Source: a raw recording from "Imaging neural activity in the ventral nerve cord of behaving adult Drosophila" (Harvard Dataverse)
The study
The authors open the dorsal thorax of adult flies, removing flight muscle and part of the gut, to image the nerve cord and neck connective by two-photon microscopy while the tethered fly moves its legs on an air-supported ball.

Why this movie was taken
One of many whole trials collected to assess the functional properties of DNa01, a pair of descending neurons with axons projecting to leg neuromeres. Left: x-z cross-section of the neck connective, 0.166 µm/px horizontally; vertical is depth (scale unknown, spots elongated by optics). Cyan: GCaMP6s (calcium); red: tdTomato (activity-independent); white: both. Spots are not individually identified and may include other axons; the fly's left/right is unrecorded. Changes shared by both colours suggest tissue motion, which is not corrected. Right: infrared side view, one snapshot per frame, so steps and walking direction are not resolved; yellow is a computed tint for pixels that moved; black where video is missing (it covers 0.7-233.5 s). 350 frames, 0.669 s apart, 0-233.5 s; each is a smoothed mean of 2 scans. Behaviour is spontaneous except for an air puff at 228.7 s. No control group.

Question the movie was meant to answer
Does calcium in these axons vary with the fly's behaviour, and do the two sides behave alike?

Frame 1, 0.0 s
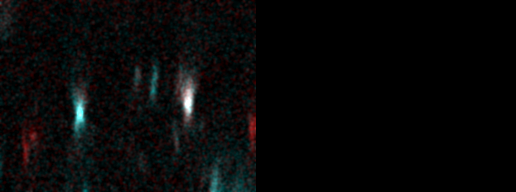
The neck connective carries all the descending axons by which the fly's brain commands its nerve cord, and here it is cut in optical cross-section, so each labelled axon appears as a spot stretched along depth by the optics. DNa01 is a pair of descending neurons, one per side, whose axons run to the leg neuromeres; work on descending neurons elsewhere links it to walking and steering. When such a neuron fires, calcium enters through voltage-gated channels, binds GCaMP6s and brightens it over a fraction of a second, then fades more slowly, while tdTomato reports only how much axon lies in the plane. The trial asks whether this calcium follows spontaneous leg behaviour and a late air puff, and whether the two sides agree.

Two strong profiles flank the midline and are probably the DNa01 pair, with fainter axons between and below them. One is dominated by GCaMP6s, whereas its counterpart carries strong signal from both proteins. That could mean higher calcium on the first side, but unequal expression or depth would look the same, so only changes over time can tell. Some lateral structures show almost only tdTomato. Video has not begun, so the fly's behaviour is unknown and this is not yet a resting baseline.

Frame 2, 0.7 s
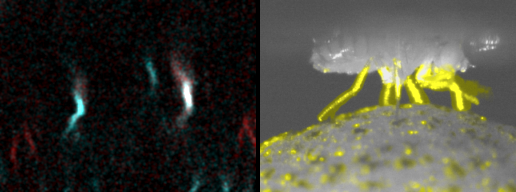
The fly is already active when video begins: its legs and the surface texture of the ball are both marked as moved, so the legs are probably turning the ball in a bout of walking, though one snapshot cannot show gait or direction. Leg motor activity also strains the opened thorax and tugs on the neck connective. The two main axon profiles now bend, and the tdTomato-rich structures at both edges split into matching forked shapes. Neighbouring axons would not reshape together in under a second, so the connective probably shifted sideways while the section was being scanned.

Neither main axon shows a convincing calcium change: one remains dominated by GCaMP6s and its counterpart still carries both proteins. A fainter axon near the midline has dropped out, probably because it moved or blurred. If DNa01 is active during this movement, it may already have been so at the start, so this opening cannot serve as a resting baseline.

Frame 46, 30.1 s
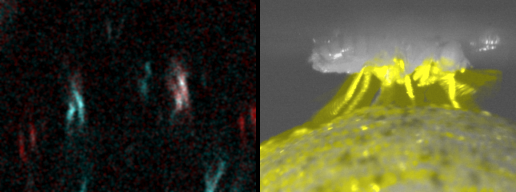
The two main axons appear to carry calcium that rises and falls with the fly's behaviour, and not always together. The counterpart is at its most GCaMP6s-rich near 15 s, in a walk during which the first axon is already fading. From about 17.5 to 21.5 s the ball is almost still and four legs are planted while the pair at one end, probably the forelegs, waves in the air as in grooming, and both axons become tdTomato-dominated. The connective shifts along depth then, but each axon's total tdTomato stays near its walking level and the midline axon keeps its GCaMP6s, so displacement alone is a poor explanation. Walking resumes by 23 s. The first axon recovers within about 3 s, whereas its counterpart stays low until 27 s and has recovered only partly now.

That fits DNa01 being quieter off walking and driven unequally on the two sides, perhaps during turning, which this view cannot test. The initial asymmetry, however, needs no difference in calcium: the counterpart carries about three times as much tdTomato throughout, and at 0 s both axons were near the top of the ranges they have since shown. Changes within each axon are therefore more telling than which side looks richer.

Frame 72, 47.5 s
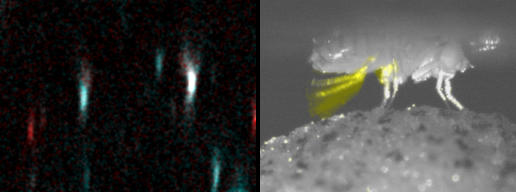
The fly keeps its legs moving and the ball turning, more weakly near 39-40 s, then stops between 46 and 47.5 s. In the last frame the ball is still and four legs are planted while the pair at the opposite end from the 20 s pause, probably the hind legs, swings in the air. This is a different act, possibly hind-leg grooming. During the walking, the lagging axon regains a balanced GCaMP6s-to-tdTomato signal by 32 s, with some fluctuation. Its partner stays GCaMP6s-rich, so both probably carry raised calcium during walking; the richer look of the partner partly reflects its much smaller store of tdTomato.

As walking ends, the first axon loses GCaMP6s while its tdTomato changes little, fitting a fall in calcium. Its counterpart has not followed: it stays near its walking balance and looks intense in both proteins because the connective has steadied and no longer splits its profile. The pause is under 2 s old, so GCaMP6s may still be decaying; this gives only partial support for quieter DNa01 off walking.

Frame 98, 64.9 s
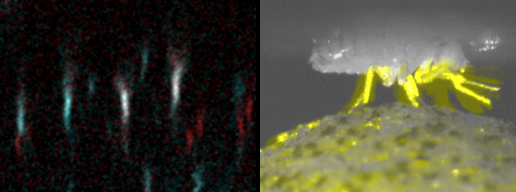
Both main axons now track the fly's walking more convincingly. By 50 s the legs have stopped swinging, and through 53.5 s the fly stands nearly still while both axons lose GCaMP6s and become tdTomato-dominated. The connective barely moves and the midline axon keeps its GCaMP6s, so this is probably a real calcium fall as firing drops and calcium is cleared. It also shows that the counterpart does decline, only later than its partner, which the 47.5 s note could not settle.

By 56 s the legs turn the ball again, yet neither axon has clearly brightened. The first gains GCaMP6s by 59 s and is rich in it by 62 s; its counterpart lags until about 65 s, as it did after the 20 s pause. The delay is compatible with slow GCaMP6s build-up, so timing cannot show whether these axons start walking or accompany it. Unequal drive, perhaps from turning, could explain the lag. At the end each axon appears twice because the connective is shifting, but paired copies agree in balance.

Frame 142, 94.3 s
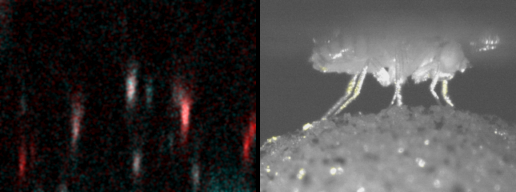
The two main axons swing through another calcium cycle, with activity apparently building in sustained walking and draining outside it. As the legs turn the ball strongly through about 75 s, the first axon becomes very GCaMP6s-rich, while its counterpart fluctuates before brightening too. A brief halt at 79.6 s leaves both with much of that signal. From about 81.5 to 83.5 s the ball is still while one end pair of legs, probably the forelegs, waves as in grooming, and by 84 s both axons have faded toward tdTomato. Leg movement alone therefore does not appear to sustain high calcium in these axons.

When the ball turns again, the first axon is GCaMP6s-rich by 85.6 s and stays so to about 88 s, whereas its counterpart regains much less. Both are already fading by 90-91 s, although the fly still walks intermittently, and by 94 s the fly is still and both are low. An extra axon profile beside the midline at 84 and 94 s shows that the connective has shifted along its length or depth, but the counterpart is also low at 90 s without that profile, and total tdTomato in both main axons is unchanged, so displacement is unlikely to explain the lows.

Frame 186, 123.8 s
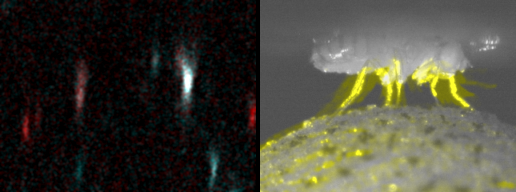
The two main axons now part company, so they probably receive separate, behaviour-dependent drive. At 99 s the fly still stands and both remain tdTomato-dominated although the extra midline profile has gone, which makes the 94 s low less likely to be a displacement effect. A halting walk begins at about 100.5 s. GCaMP6s rises in both, and more in the counterpart, which regains over half of its usual range by 104-106 s while the first axon stays in the lower part of its own. By 109 s the counterpart has fallen back and the first axon shows a small gain; at 113.7 s the fly is briefly still and both are low.

The legs then swing more widely and the ball turns strongly. The counterpart brightens by 119 s and by 122-124 s is about as GCaMP6s-rich as at its 15 s peak, while the first axon stays low and tdTomato-dominated from 115 s on. Shared tissue motion or fixed expression cannot easily produce a rise in one axon alone, and neither can a common walking signal. A turn to one side could: in electrical recordings, DNa01 firing predicts steering toward its own side (PMC12279373). Direction is unseen here. The counterpart can thus lead as well as lag, and walking does not always raise both.

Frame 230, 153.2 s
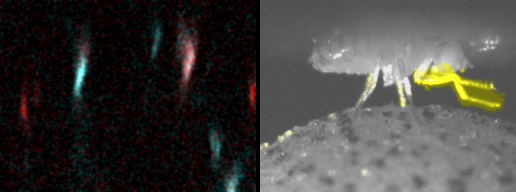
Within one continuous walk the first axon switches on while its counterpart is already high, which strengthens the case that each gets its own drive rather than a shared walking signal. The legs turn the ball vigorously from 124 to 151 s, yet the first axon stays tdTomato-dominated until 128.5 s, then climbs to GCaMP6s-rich by about 133 s and stays near its maximum to 150 s. Its counterpart, at the top of its range to 128.5 s, eases only a little and stays well raised to about 146 s, so for over 10 s both carry high calcium. It then declines to roughly half its range by 150 s while the fly is still walking. It looks tdTomato-leaning at 148.5 s mainly because it holds about three times as much tdTomato as the first axon, so this is not a full exchange of sides. The connective is shifting and splits the profiles, but the first axon's two copies agree at 148.5 s, so movement cannot easily explain its rise. A change in turning direction could, though it remains unseen.

By 153 s the ball is still and one end pair of legs, probably the forelegs, waves as in grooming. Both axons are starting to fall, the first from a higher level in its own range, as slow clearance after reduced firing would produce.

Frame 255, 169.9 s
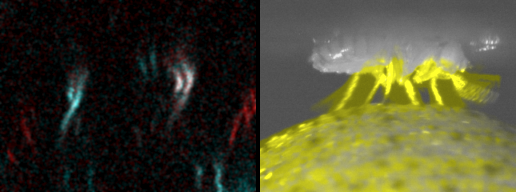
Both main axons go through another fall and rise in calcium, this time in the same direction, so their separate drives can still rise together as walking resumes. The ball is still from 152.5 to 158 s, with the leg pair waving until 156 s and then at rest. The first axon loses its GCaMP6s dominance by 156 s and is dim and balanced by 158.6 s, and the counterpart falls further, to its lowest GCaMP6s so far. Each loses about half of its raised signal every 2-3 s, so slow clearance is the likelier reason the first axon was still bright at 153 s.

The connective is displaced and splitting at 156-158.6 s, yet the copies of each main profile all remain low in GCaMP6s, so tissue movement does not by itself produce the high-calcium appearance. Walking resumes at about 158.6-159 s with both axons still low, and the ball turns strongly by 160.5 s. Both then regain about half of their own ranges by 162.6 s. The counterpart continues to about 165 s, while the first axon holds there and climbs again after about 167 s, so neither side consistently lags. Calcium does not visibly precede this bout, but slow GCaMP6s could hide earlier firing.

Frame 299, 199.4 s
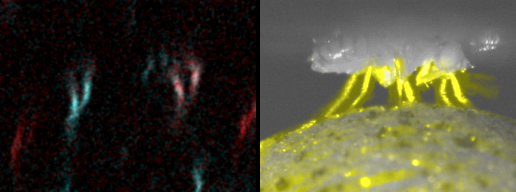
Both main axons hold raised calcium through sustained walking, and both lose it within about 4 s once the fly stops. While the legs turn the ball from 170 to 185 s, the first axon stays GCaMP6s-rich. Its counterpart gains GCaMP6s to a maximum near 172-178 s, then eases to about half of its range by 185 s with no break in the walk. The ball pauses at 189-190.5 s with both axons still bright, turns again briefly at 191-192 s, and from 192.7 s the fly is motionless. At 194.7-195 s the counterpart is low while the first axon has dimmed but keeps more GCaMP6s; by 197 s both are low. Probably firing dropped on both sides, and the first axon, starting higher in its range, took longer to clear.

Extra profiles near the midline appear during this stillness, as in some earlier lows, so the connective may settle differently when the legs rest, a behaviour-linked confound. Total tdTomato in both main axons is unchanged, however, so the lows are unlikely to be axons leaving the plane. The fly walks again from 197.4 s. By 199.4 s the extra profiles are gone and the first axon is GCaMP6s-rich, while both copies of the counterpart have regained only part of their signal; its recovery trails here.

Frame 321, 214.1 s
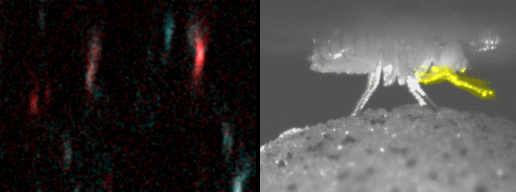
Both main axons complete another cycle: calcium rises while the fly walks and drains once it stops. As the legs turn the ball through 206.7 s, apart from one brief halt with leg waving at 200 s, the first axon stays GCaMP6s-rich. Its counterpart climbs slowly from tdTomato dominance to near balance by about 207 s, so its low at 199 s was partly a delayed or weaker recovery. The ball is still from 208 s. Both axons then fall together, each dropping to about a third of its own range by 209.5 s and a tenth or less by 214 s, losing half of the remaining signal every 2-3 s. The counterpart looks tdTomato-dominated sooner because it holds about three times as much tdTomato, not because its calcium drains earlier.

The connective has shifted along depth, but at 214 s the counterpart's tdTomato is strong while its GCaMP6s is low, so it has not simply left the plane, and the midline axon beside it keeps its GCaMP6s. The end pair of legs, probably the forelegs, waves at 207-210 s, rests, and waves again from 212 s, and this second bout begins with both axons already low yet raises neither. That strengthens the link to walking rather than leg movement in general, and gives a low state shortly before the air puff.

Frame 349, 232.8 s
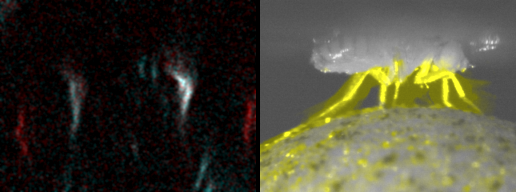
The air puff at 228.7 s is followed at once by vigorous walking and by calcium rises in both main axons, with different timing. Before it, probable foreleg grooming lasts to about 219 s and stillness follows, and both axons reach their lowest GCaMP6s of the trial. A brief spontaneous turn of the ball at 223.5 s comes before a modest GCaMP6s gain in the first axon, which remains at 226.8 s with the fly standing, so that gain began before the puff. The counterpart does not share it. After the puff the first axon rises first, is GCaMP6s-rich in both of its copies at 230.1 s, and has fallen back by 231.5 s. The counterpart is still tdTomato-dominated at 229.5 s, climbs steeply as its partner drops, and reaches balance by 231.5 s, staying bright at 232.8 s. Its lateral neighbours remain almost purely tdTomato, so displacement is a poor explanation.

Both sides therefore probably received strong drive within about 2 s of the puff, only briefly in the first axon, and the rapid hand-over could follow a change in turning. One puff cannot separate a response to air from walking or turning, and slow GCaMP6s hides the onset. Across the trial, calcium tends to follow walking, and the two sides often disagree; cell identity and turning direction remain unproven.

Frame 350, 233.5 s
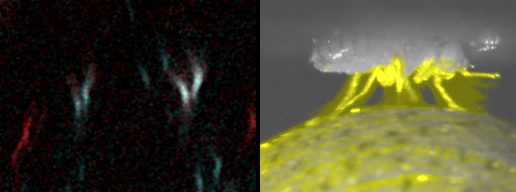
Both main axons carry calcium into the last frame as the fly keeps walking about 5 s after the puff. The legs have all changed position, one now stretched out clear of the ball, and movement marks much more of the ball's surface, so locomotion is still vigorous and may be faster. Both axons fork in the same way within 0.7 s, and the midline axon appears doubled, as expected if the connective shifted between the averaged scans, probably tugged by the walking movements. Both copies of the counterpart stay bright in GCaMP6s as well as tdTomato, so its late rise was not a passing displacement effect. The first axon leans slightly further toward GCaMP6s, but one frame of change during such motion is within the usual flicker.

The movie ends before the fly stops, so the decay after the puff is unseen. The trial supports calcium that varies with walking and differs between sides, but cannot show whether these axons command the movement or report it.

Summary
DNa01 neurons carry commands from the brain to the leg neuromeres. Firing admits calcium, which brightens GCaMP6s quickly and fades more slowly, while tdTomato reports how much axon is in the plane. Two strong axon profiles, probably the DNa01 pair, gained and lost GCaMP6s as the fly alternated between walking and other states, while their tdTomato stayed level. GCaMP6s was typically about twice as high in walking as on a still ball in the first axon, and 1.6 times in its counterpart. Both drained in pauses near 20, 53, 94, 158, 197 and 214 s, with half of the raised signal lost every 2-3 s. The counterpart holds about three times as much tdTomato, so it looks less calcium-rich even when both are high. Judged against its own range, it recovered later than the first axon after 22, 56 and 197 s, but more at 104 s and about equally at 162 s. From 115 to 128.5 s it was at its peak while the first axon stayed low in strong walking; the first then rose by about 133 s and both were high. After the puff at 228.7 s the fly walked at once; the first axon rose briefly at 230 s and the counterpart was raised by 231.5 s. The connective shifted repeatedly, splitting profiles, but paired copies usually agreed in balance, so the ratio changes are probably largely calcium.

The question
Partly. Calcium in these axons does vary with behaviour: it tends to be higher in walking and to drain when the ball is still (53.5, 158.6 and 211-214 s). The relation is loose, because one side can be low during strong walking (the first axon at 115-128.5 s, the counterpart at 26-27 s) and calcium outlasts walking by a few seconds (47.5 and 189 s). The two sides do not behave alike. They often fall together and at similar speeds, but they can rise separately, as at 119-124 s for the counterpart alone and 25-27 s for the first axon. The movie cannot show whether turning explains this, whether calcium precedes movement, whether the puff acts directly, or whether both axons are DNa01.

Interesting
First, one axon stayed low for over 10 s of walking while the other was at its peak, then switched on within the same walk (115-133 s); after the puff one fell as the other rose (230-231.5 s). The drives may differ as the fly steers: in electrical recordings DNa01 firing predicts steering toward its own side (PMC12279373). I am confident of the dissociation but not of its cause here. Recording ball rotation with motion-corrected ratios, then silencing or activating one side, would test it.

Second, leg waving on a still ball, probably foreleg grooming (18-21, 82-83, 153-156 and 207-219 s), did not visibly raise calcium, and both axons continued to fall in a bout that began at 212 s with calcium already low. These axons may be recruited for locomotion rather than for any leg movement. Confidence is moderate to good in this fly. Many scored grooming and walking bouts would test it.

Third, the fainter midline axon kept a nearly constant GCaMP6s signal through the lows of the main pair and did not follow walking. It may be tonically active, or its GCaMP6s may simply be at a resting level with little tdTomato beside it; confidence is low. Tracing it to its cell body and recording its firing electrically would distinguish these.

